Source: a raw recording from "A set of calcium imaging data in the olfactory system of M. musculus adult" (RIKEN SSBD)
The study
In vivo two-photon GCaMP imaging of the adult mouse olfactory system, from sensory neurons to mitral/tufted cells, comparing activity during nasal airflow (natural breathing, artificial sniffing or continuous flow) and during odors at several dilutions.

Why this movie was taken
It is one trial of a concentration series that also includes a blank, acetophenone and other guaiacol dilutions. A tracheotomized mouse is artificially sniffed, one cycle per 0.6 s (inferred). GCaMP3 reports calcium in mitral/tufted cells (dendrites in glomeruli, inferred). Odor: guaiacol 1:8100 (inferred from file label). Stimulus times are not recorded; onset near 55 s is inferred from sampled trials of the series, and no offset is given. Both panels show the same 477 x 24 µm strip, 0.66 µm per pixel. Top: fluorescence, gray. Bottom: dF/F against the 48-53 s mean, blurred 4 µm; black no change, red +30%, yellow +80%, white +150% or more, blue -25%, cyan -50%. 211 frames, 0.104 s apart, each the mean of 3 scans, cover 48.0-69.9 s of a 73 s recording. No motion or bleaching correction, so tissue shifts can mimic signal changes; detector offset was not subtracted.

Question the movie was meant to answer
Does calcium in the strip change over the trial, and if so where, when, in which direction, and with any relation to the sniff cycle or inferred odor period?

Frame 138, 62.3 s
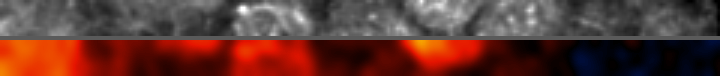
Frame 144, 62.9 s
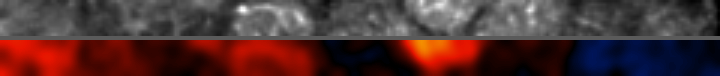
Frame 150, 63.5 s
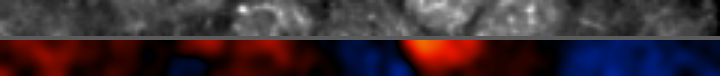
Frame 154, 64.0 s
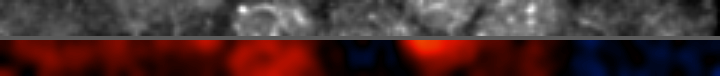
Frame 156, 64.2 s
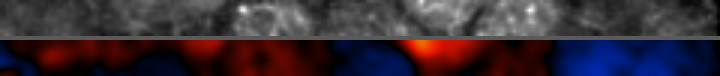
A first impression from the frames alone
A weaker responder switches to nearly opposite sniff phase as the odor response ends. Seen: during the plateau this glomerulus peaks shortly after the dim-core glomerulus. After about 62 s it is high in its neighbours' troughs (62.4, 63.0, 63.6, 66.0 s) and falls as they rise, until about 66.7 s. At 65.9 s it is strongly raised while the dim-core glomerulus is near baseline and the right end is about 15% low. The notes measured cycles stretched to about 0.7 s near the change and the same behaviour at 1:2700. Inference: its excitation slips later in the sniff as odor wanes, or inhibition now cuts the early part of its beat and leaves a late or rebound peak. If real, one glomerulus's sniff phase reports declining odor, not only strength or identity. A uniform brightness change cannot produce opposite signs; a tilt or focus change still could.

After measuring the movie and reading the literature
One glomerulus shifts its sniff rhythm after odor
In one mouse, one small smell-processing unit shifted to a much later, roughly opposite beat of the artificial sniff cycle soon after the odor apparently ended, in 4 of 4 single odor trials and not in the one no-odor trial; the cause is untested.

Tests that would settle the cause could not be run: there is no airflow or valve record, odor measurement, sensory-axon imaging, inhibition block or repeat trial. What follows is one glomerulus in one mouse, with one trial per stimulus.

The observation is there. During the guaiacol 1:8100 plateau this glomerulus peaks about a quarter cycle (83 deg) after the right-end region. From 62.2 s it lags 232-250 deg, then fades toward its start phase. Against a fixed clock the neighbour stays put and this glomerulus moves. Across the four odor trials, 22 of 24 post-odor cycles are more opposite than aligned, against 1 of 48 before odor. The blank shows no inversion in either window. 'Opposite' is approximate: 15 of 24 cycles lie within 45 deg of antiphase. The reader's stretched cycles are the glomerulus's own slip.

The processing is an unlikely source. Each frame averages three scans, about 5.8 samples per sniff, and this acts alike on all glomeruli; the blank underwent the same processing. The 24 um strip cuts the glomerulus, so axial motion remains unmeasured. Lateral shifts are 0.1 um or less, similar before odor, and equally sniff-coherent in the blank. The inverted area follows the glomerulus outline. Post-odor clipping is nil and linear deconvolution keeps the lag.

Several measurements limit the claim. After 1:100 the dim-core glomerulus also drifts late, and the two correlate at +0.40. During acetophenone the reference beat almost vanishes, so only the clock supports the change there. Post-odor lags span 163-262 deg. A strong guaiacol glomerulus at the left end never inverts.

The interpretation is partly supported. The shift follows an odor offset that I infer from valve-like transients in the blank. Phase does not follow calcium level alone, since similar levels at onset and after odor give 31 and 232 deg, but onset is brief and intranasal concentration is unknown. Ordinary latency lengthening as odor falls is therefore a live account, and lag already drifts later on the plateau. Washout of residual odor and sniff-driven inhibition also remain, each with one observation against it as sole cause.

The nearest paper I opened, PMC6597857, reports suppression by clean-air inhalation and proposes removal of odor components in the nose. What is left as new is the within-trial shift in the same glomerulus after an applied odor. The likely source paper (Iwata et al. 2017) was not readable and may plot these traces. Airflow recording with sensory-axon imaging, then local GABA receptor block, would decide.

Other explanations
1. Motion or focus (about 0.05). Some small lateral motion is sniff-coherent (coherence up to 0.87), and Cl is cut by the strip's upper edge. Against: shifts are 0.1 um or less before and after odor alike; the blank has the same coherent shift after 62 s (coherence 0.87) without inversion; neighbours do not invert. Axial motion was not measurable.

2. Reference drift (<0.03 as full account). R is steady in this trial, but moves about 20 deg earlier after 1:2700 and about 40 deg earlier after 1:100. Cl moves far more on the fixed clock (1:100: 324 to 139-150 deg; acetophenone: 359 to 233-245).

3. Detrending of a falling trace (<0.05). Against: it continues to 69.6 s at 1:100 and acetophenone and appears in raw peaks.

4. GCaMP3 kinetics or saturation (about 0.05). Linear decay cannot give it; nonlinearity is not excluded at 1:100 and acetophenone, where 3-4% of plateau pixels clip.

5. Ordinary latency lengthening as odor falls (about 0.3). For: Cl peaks later at weak dilutions (72-83 deg) than at 1:100 (327), and already drifts later on the 1:8100 plateau (about 75 to 107 deg). Against: the hysteresis with calcium level, which is suggestive only.

6. Clean-air washout (overlaps rival 5; together about 0.5).

7. Phasic inhibition or rebound (about 0.3).

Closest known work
Nearest: PMC6597857 (opened). Artificial inhalation with two-photon imaging; a small fraction of cells are suppressed by clean-air inhalation, and the authors propose that odor components in the nose are transiently removed by each inhalation. Same: clean sniff lowers calcium, same candidate cause. Left as new: a shift in the same glomerulus between odor and post-odor periods of a trial, at 0.6 s cycles, after an applied odor.

PMC13066794 (passages opened): post-odor responses anticorrelated with odor responses across glomeruli; no sniff-phase analysis in the passages read.

PMC8059884 (passages opened): glutamate input timing and inhalation coupling vary with odor and concentration; supports a sensory origin.

PMC7378796 (passages opened): sniff-locking and odor-evoked phase shift, not after odor.

PMC4672005 (passages opened): timing changes with concentration and adaptation, during odor.

PMC3610170 (passages opened): apparent offset responses can follow sniff bursts; here sniffing is artificial.

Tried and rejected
Rejected: lateral motion (the first script failed); reference drift and sniff slowing; scattered light from neighbours; display clipping after odor and linear indicator decay.

Results against or narrowing the reading:
- Only 15 of 24 post-odor cycles are within 45 deg of antiphase; Cl-R correlation is weak at 1:8100 (-0.45) and 1:2700 (-0.30).
- Cl-Dim is positive after 1:100 (+0.40); Dim also drifts late there.
- Post-odor lags spread over about 100 deg (163-262), so they do not converge on one phase.
- Post-odor coherence at 1:100 is less secure (0.81, p = 0.0135), and its first cycle is 89 deg.
- During acetophenone R is almost silent and Cl-R coherence is low (0.49, p = 0.21; 4 of 6 plateau cycles fall in 90-270 deg), so 'normal phase, then inverted' rests on the fixed clock there.
- On the weak-odor plateaus Cl is already about a quarter cycle late (3 of 12 cycles above 90 deg).
- The far-left glomerulus does not invert. A small second spot shifts with low coherence (0.35-0.79 in three trials) and shows no clear inversion at 1:2700.
- 'Weaker responder' does not hold: Cl responds strongly at 1:100 and to acetophenone.
- Folded cycles could not separate inhibition from late input.

